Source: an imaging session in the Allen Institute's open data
# Inhibitory cells in visual cortex are busiest when the mouse grows restless

About every five minutes, this mouse gave up its visual task and went for a slow walk. The inhibitory neurons of its primary visual cortex often began to surge together half a minute or more before the walk, as the mouse fidgeted and its licking died away. They peaked as the walk began. Cells near the surface then faded although the legs kept going, and deeper cells held on. When the walk ended, the network usually went quiet and the mouse returned to work.

Late in the hour a third condition spread through the rest periods. The cells began to ring at about four beats per second, rising together even while the screen was blank. Through all of this they went on signalling picture changes, including those the mouse ignored. The session shows how closely inhibitory cells follow the state of the animal, and how differently that state reaches different depths.

## The circuit and the experiment

Cortical inhibitory neurons release GABA and fall into a few families. Parvalbumin cells pool the activity of nearby excitatory neurons and inhibit their cell bodies. Somatostatin cells inhibit dendrites. VIP cells mainly inhibit other inhibitory cells. Layer 1, just under the surface, holds neurogliaform and related cells, which sit among fibres arriving from distant parts of the brain. All these families receive both visual drive and neuromodulators such as acetylcholine and noradrenaline.

In this male mouse, nearly four months old, inhibitory neurons of all families were targeted with the calcium indicator jGCaMP8s. The families cannot be told apart here. The Allen Institute imaged eight planes in a column 400 µm wide, from 40 to 310 µm deep, which spans layer 1 and layer 2/3. The account rests on 502 cell bodies, each sampled 9.5 times a second. Activity is given as ΔF/F, the percentage by which a cell's fluorescence exceeds its baseline.

One of eight natural pictures flashed for 250 ms every 750 ms. After several repeats the picture changed, and a prompt lick earned water. An early lick postponed the change, so changes came fastest when the mouse was idle. This was the first training stage to use natural pictures, and the mouse was no expert: it answered 91 of 262 changes. When still, it answered 44% of changes and licked at 10% of comparable repeats. No pupil or eye measurements were available, so arousal is inferred from movement and licking.

## A shared tide rises as the mouse fidgets and then walks

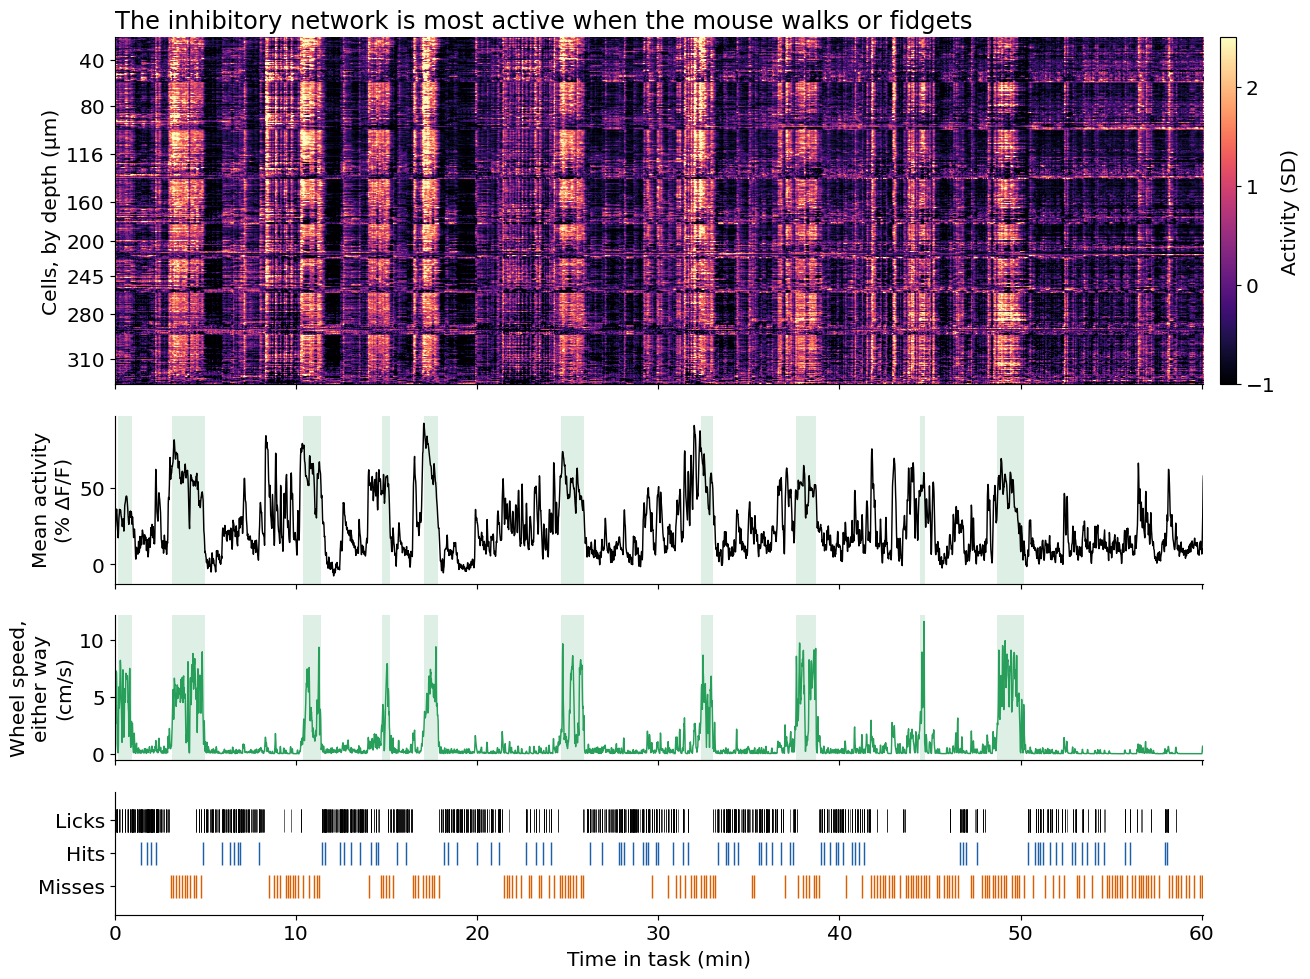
The mouse took ten walks (green bands), typically 53 s long, at only about 5 cm/s. Walking raised the mean activity of the cells from 17% to 51% ΔF/F. It excited 81% of them and suppressed 4%. It also all but ended the task: the mouse answered 1 of the 43 changes that arrived while it walked.

One common signal accounted for 40% of the cells' flash-to-flash variation, and for 32% even when the mouse was still. It covered the whole column. With the effect of the pictures set aside, cells 20–50 µm apart had a correlation of 0.39, and cells more than 300 µm apart a correlation of 0.34.

The tide often came in well ahead of the walk. Between 40 and 10 s before walking began, mean activity was already 37%, against 18% at times away from walks. Licking had dropped from 43 to 11 licks a minute, although the mouse was making almost no forward progress. Between 10 and 40 s after a walk, activity was down to 12% and licking was back at 54 a minute.

These early surges came with movement. The 46 large surges outside walks lasted about 6 s each, and nine in ten were accompanied by slight rocking of the wheel, near 1 cm/s. Yet they reached the range seen in full walking. Only about half were followed by a walk within a minute. The cells therefore seem to report a restless state more than a speed.

Idleness alone did not excite them. In long pauses from licking with the wheel motionless, activity was about 14%, the same as in motionless moments of work.

Other work has shown that locomotion excites VIP, somatostatin and parvalbumin cells alike during visual stimulation (Pakan et al., 2016). A diffuse neuromodulatory input is the probable cause of so broad a signal.

## Shallow cells fade during a walk, and deep cells hold

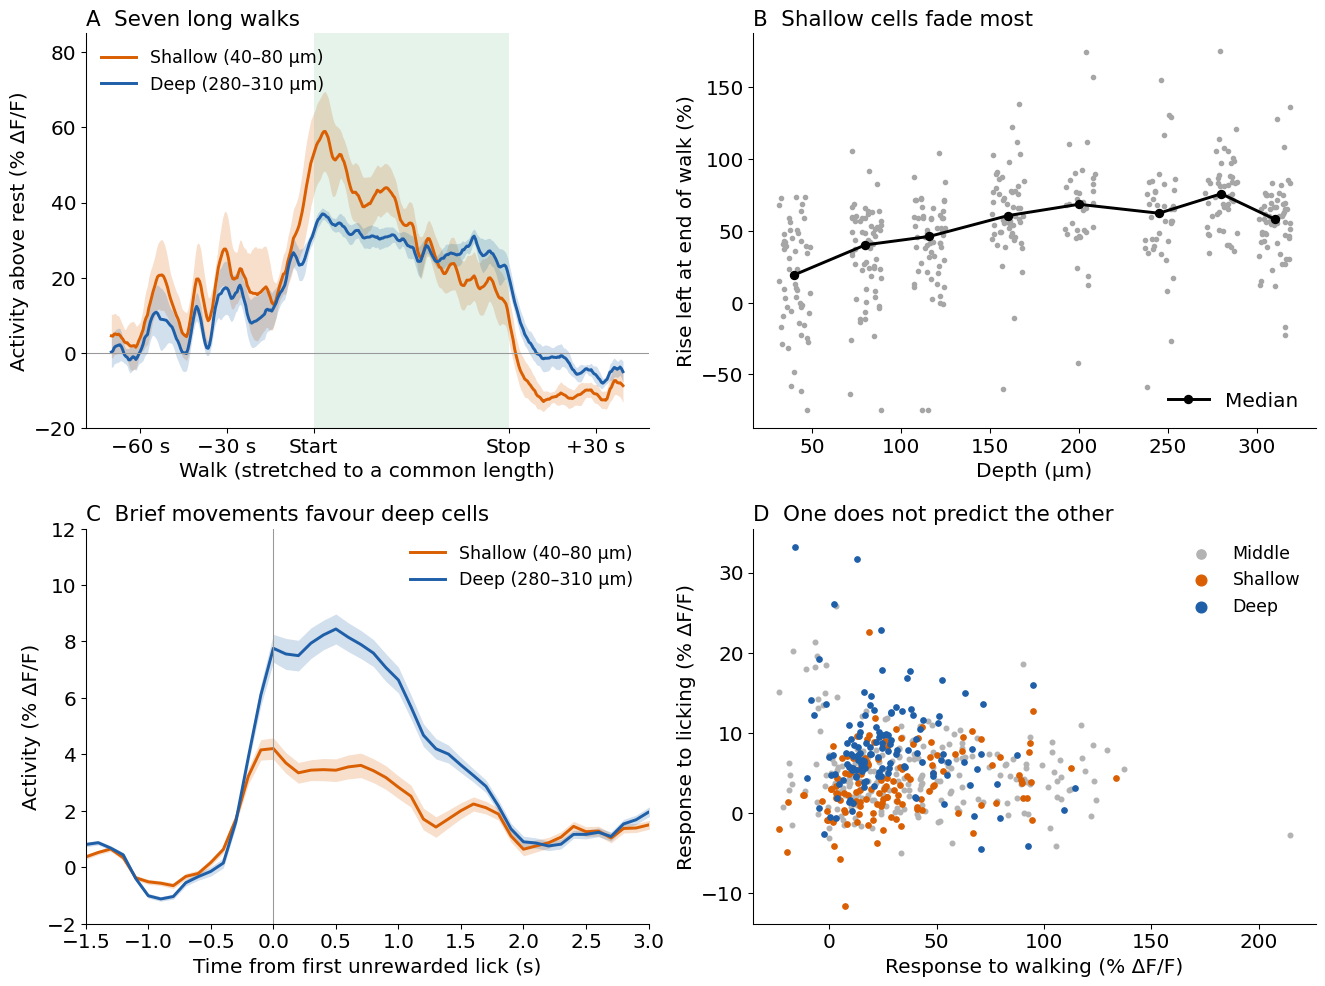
Seven walks that began during the task lasted about 40 s or more (panel A). In their first 15 s, the 132 cells at 40–80 µm stood 51 percentage points above their resting level. In the last 15 s they stood only 16 points above it, keeping 30% of their rise. The 133 cells at 280–310 µm started lower, at 34 points, but kept 71%. The mouse had not slowed: its speed averaged 4.4 cm/s at the start and 4.8 cm/s at the end. An eighth long walk, already under way as the task opened and broken by free rewards, showed little fading.

The gradient lay mostly in the top 160 µm (panel B). The median cell kept 19% of its rise at 40 µm, 40% at 80 µm and 60% at 160 µm, with no steady trend below that. Cells at any one depth varied widely. Even so, the shallow group faded more than the deep group in six of the seven walks. The difference survived allowance for the pictures on the screen. It also survived full subtraction of the neuropil, the glow from fibres around each cell.

Inhibitory activity thus shifts downward in the course of a single walk, away from the cells in and near layer 1 that are placed to inhibit the dendritic tufts of excitatory neurons. It also shifted over the hour. Shallow cells began the first five of these walks 55–81 points above rest, far ahead of the deep cells. They began the last two at only 17 and 26 points, behind the deep cells' 39 and 49, although drifting focus may have contributed.

Two known signals have time courses that match a single walk. Noradrenergic and cholinergic axons in cortex both become active before walking. The noradrenergic activity then decays, while the cholinergic activity lasts throughout (Reimer et al., 2016). My guess is that shallow cells follow the first more closely and deep cells the second. Shallow cells might instead simply adapt to a steady input. Neither transmitter was measured.

## Brief movements favour deep cells

The mouse made 221 bouts of unrewarded licking away from any walk or picture change, most with a small jerk of the wheel. Inhibitory cells began to rise about 0.3 s before the tongue touched the spout, roughly as the body began to move, and stayed up for 1–2 s (panel C). Licking excited 87% of the deep cells and 53% of the shallow ones, and the deep response was twice as large, 7.9% against 3.6% ΔF/F.

The signal is not specific to licking or to water. The mouse also twitched the wheel 46 times without licking, and those twitches recruited much the same cells (rank correlation across cells, 0.79).

Most cells were excited by both licking and walking. The surprise is that the size of one response said almost nothing about the size of the other (correlation 0.05; panel D). Noise does not explain this, since the pattern across cells repeated almost exactly between alternate lick bouts (0.95). Of the 19 cells that walking suppressed, 12 were excited by licking.

This circuit probably receives at least two movement-related influences, one for the onset of an action and one for a sustained state. Inhibitory subtypes are known to differ in their response to state, in step with the acetylcholine receptors they express (Bugeon et al., 2022). A cell that gets fast excitation at movement onset, and slow inhibition from acetylcholine or from VIP cells, would behave like those 12. That wiring is a guess.

## The cells register the changes that the mouse ignores

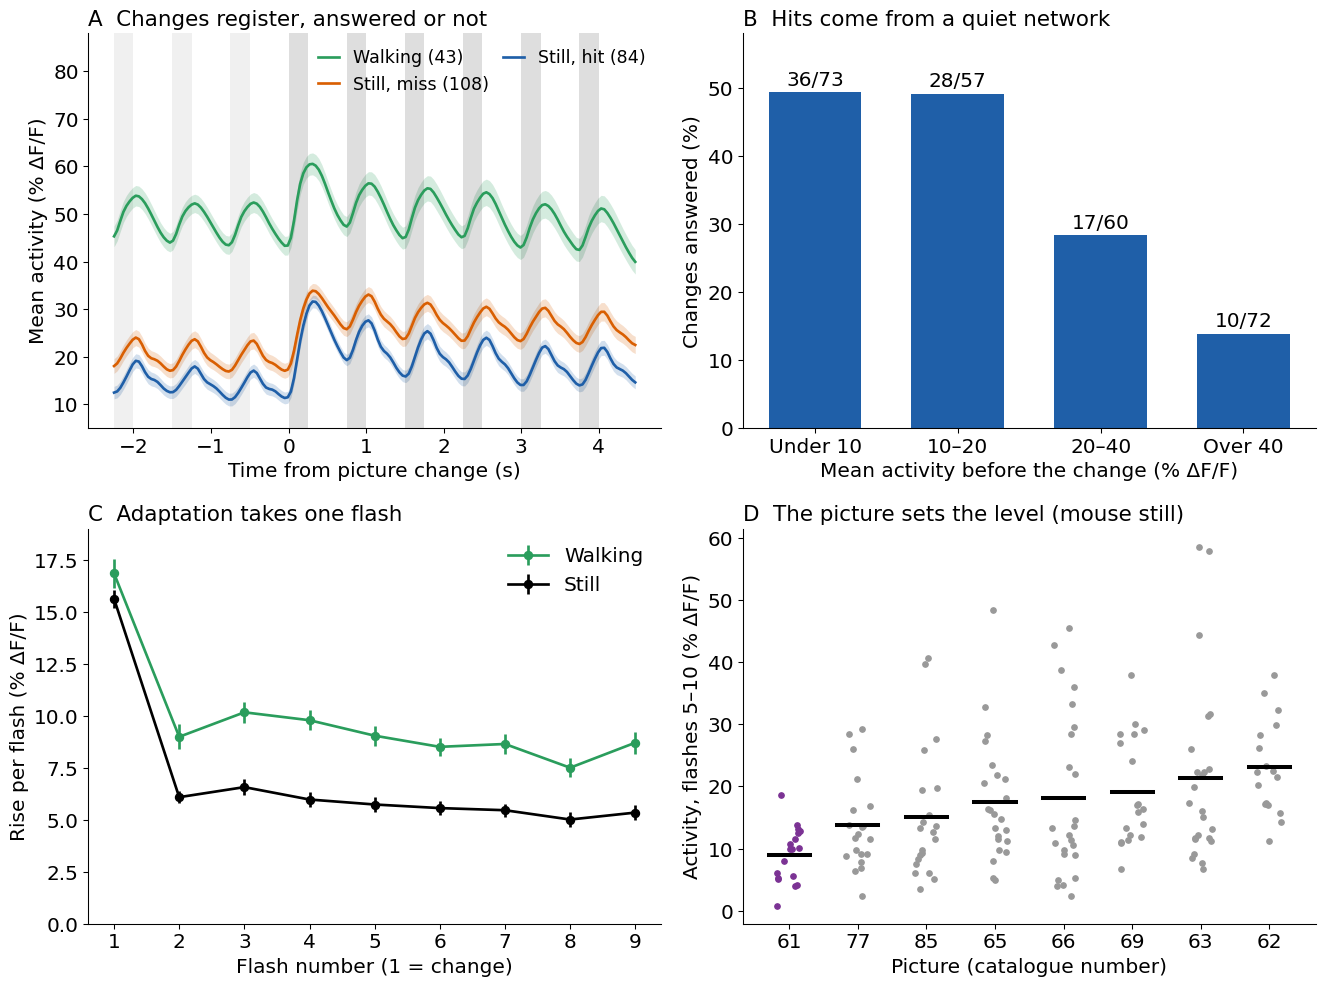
A changed picture drove 86% of the cells more strongly than the flash before it. The population responded whether the mouse answered, sat through it or was walking (panel A). On trials held out for testing, it distinguished a change from the preceding repeat with 96% accuracy on hits. Accuracy was 87% on misses at rest and 88% during walking, where chance is 50%.

Walking did not blur the picture itself. The rise after a single flash identified it among the eight pictures 88% of the time during walking and 73% of the time at rest, or 68% when the resting mouse had stopped licking. The cells' overall levels, which carry over from earlier repeats, identified it about 95% of the time, walking or still. The response to a change was somewhat larger on hits than on misses at rest, 17% against 14% ΔF/F. That gap became uncertain once the picture, the time in the session and prior activity were allowed for.

The level of activity before the change did predict the outcome (panel B). The mouse answered 49% of changes when mean activity was below 20% ΔF/F, and 14% when it was above 40%. Walking explains only part of this. In the first 40 minutes, with the mouse still, it answered 40 of 52 changes below the 20% level and 17 of 44 above it. In the last 20 minutes it missed most changes even from a quiet network, and the relation was no longer reliable.

It would be tempting to conclude that strong inhibition blinds the cortex, but the evidence runs against that. Visual information was largely intact, and false licks fell along with hits, from 16% of repeats at the lowest activity to 1% at the highest. High activity more probably marks a state in which the rest of the brain is not acting on what the visual cortex reports.

## Adaptation is nearly complete after one flash

In the still mouse, a new picture raised mean fluorescence by 15.6 percentage points. Its second flash raised it by 6.1 and its ninth by 5.3 (panel C). One exposure of a quarter of a second thus produced about nine-tenths of the decline. Lingering calcium is unlikely to be the explanation, because estimated firing showed the same step.

The contrast between new and repeated pictures depended on state. A change evoked 3.1 times the preceding response at rest and 2.0 times during walking, because walking strengthened the responses to repeats. Changes stood out most in the quiet state, which was the state in which the mouse used them. At rest the ratio was 4.0 at 40 µm and 2.6 to 2.8 at 245–310 µm, but estimated firing showed little of this depth gradient.

The likely mechanism is adaptation in the excitatory pathway that feeds these cells, such as depression of recently used synapses. A new picture would arrive through fresh synapses and escape it, so no prediction is needed.

A slower decline ran over the hour. From the first 20 minutes to the last, responses to repeats at rest fell by 34% and responses to changes by about 10%. Responses to repeats during walking fell by a third as well, so drowsiness alone does not explain it. Habituation is plausible, but the tissue also dimmed by 8–12% and the focus drifted by up to 10 µm.

## Most cells follow the flash, and one picture quiets them

Flashes excited 93% of the cells, which typically peaked 0.3 s after onset. Only five cells were suppressed. These figures depend on the neuropil, which follows the flash too. With all of it subtracted, 74% of cells were excited and 7% suppressed.

Either way, suppressed cells were scarce. In mice with long experience of this task, familiar pictures suppress about 60% of VIP cells, which ramp up between flashes. Novel pictures excite them instead (Garrett et al., 2020). Here only 2% of all cells rose at the end of the grey interval, or 6% with the stricter subtraction. The network resembles the novel-picture condition, as might be expected early in training. One session with no VIP label cannot establish that.

The cells were broadly tuned. The median cell gave at least half its best response to five of the eight pictures. Their preferences did not cancel out across the population, however. During repeats of one picture, number 61, mean activity at rest settled at 9% ΔF/F, against 18% for the other seven (panel D). With movement and time allowed for, this picture lowered 224 cells. No other picture lowered even half as many, and shuffled picture labels never gave more than 87. The effect was not detectable in the four runs of that picture during walking.

Forty-six cells went the other way and were more active during picture 61. Of these, 36 lay at 200 µm or deeper, and as a group they had nearly twice the average response to licking. They may be a distinct type.

Broad, shared tuning is what one expects of cells that pool many excitatory neighbours. Picture 61 may offer little contrast to this patch of the visual field, but the pictures were not available to check.

## A four-per-second rhythm grows over the hour

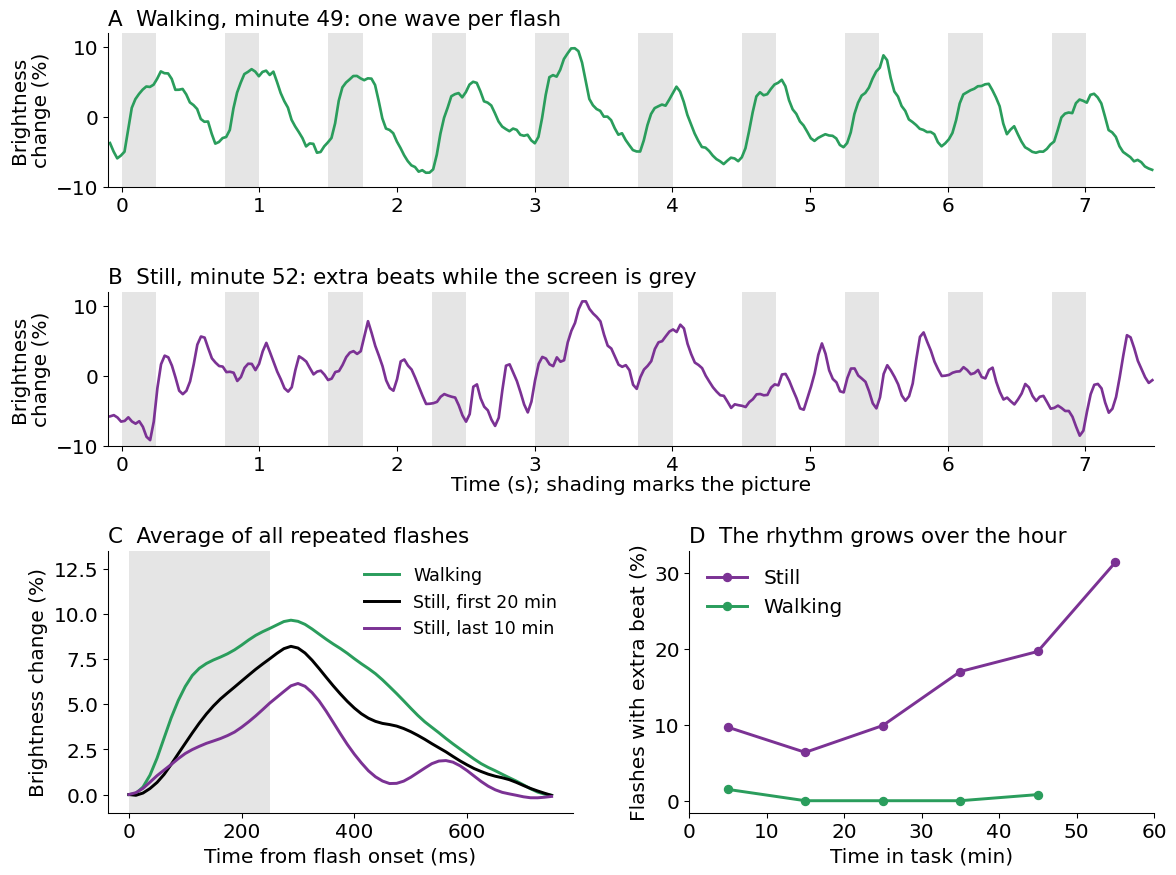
The planes were scanned in four staggered pairs, so together they sample the population about 38 times a second. At that resolution, the walking mouse's cells gave one smooth wave per flash (panel A). In the still mouse the wave often broke into beats about 260 ms apart, close to 4 Hz (panel B shows a strong example). Three such beats fill one flash cycle, so the flashes may set the pace. The clearest extra beat came about 570 ms after flash onset, when the screen had been grey for more than 300 ms (panel C).

At rest, this beat followed 10% of flashes in the first ten minutes and 31% in the last ten (panel D). A looser count of any peak late in the grey interval rose from 18% to 41%. Walking all but abolished the beat, which followed only 4 of 677 flashes. It followed none of the 110 flashes in the final walk, just before the period when it was commonest. Bleaching or drifting focus could not switch off and on in that way.

In the last ten minutes, 63% of the cells were locked to the rhythm (47% with all the neuropil subtracted), including 86% of those at 310 µm. Of the locked cells, 99% peaked within a sixth of a cycle of the common phase. Brain movement would tend to brighten some cells and dim others. The rhythm also grew just as much when the wheel was motionless and the mouse was not licking.

The stimulus mattered. In the last 20 minutes the beat followed 10% of changed pictures but 37% of their first repeats. Depending on the picture, it followed between 12% and 53% of later repeats.

Visually evoked 3–5 Hz oscillations are known in mouse visual cortex, where they reduce responsiveness and, unlike here, can appear in aroused mice too (Einstein et al., 2017). They have been tied to the loop between thalamus and cortex (Nestvogel and McCormick, 2022), and familiar stimuli evoke a similar rhythm (Gao et al., 2021). The inhibitory cells here may be driven by that loop. The growth could reflect increasing familiarity, or falling arousal as the mouse drank its fill. The two cannot be separated in this session.

The rhythm did not explain individual errors. Late in the session, the mouse answered 12 of 34 changes that came just after a beat and 15 of 49 that did not.

## What this session suggests

In this one mouse, the inhibitory network moved among three conditions. In the restless one it was highly active and carried clear visual information, and the mouse seldom responded. In the quiet one, changes stood out sharply against repeats and the mouse did its best work. Late in the hour the quiet condition became rhythmic, and performance fell, although not beat by beat.

All of these are correlations, and the slow cycle rests on ten walks. Excitatory cells were not recorded, so more inhibitory activity need not mean that the cortex as a whole was more inhibited. The most useful next step would be to identify these same cells by their genes. That would show whether the fading shallow cells and the deep cells that mark brief movements are known families, or whether depth shapes a cell's behaviour across families.

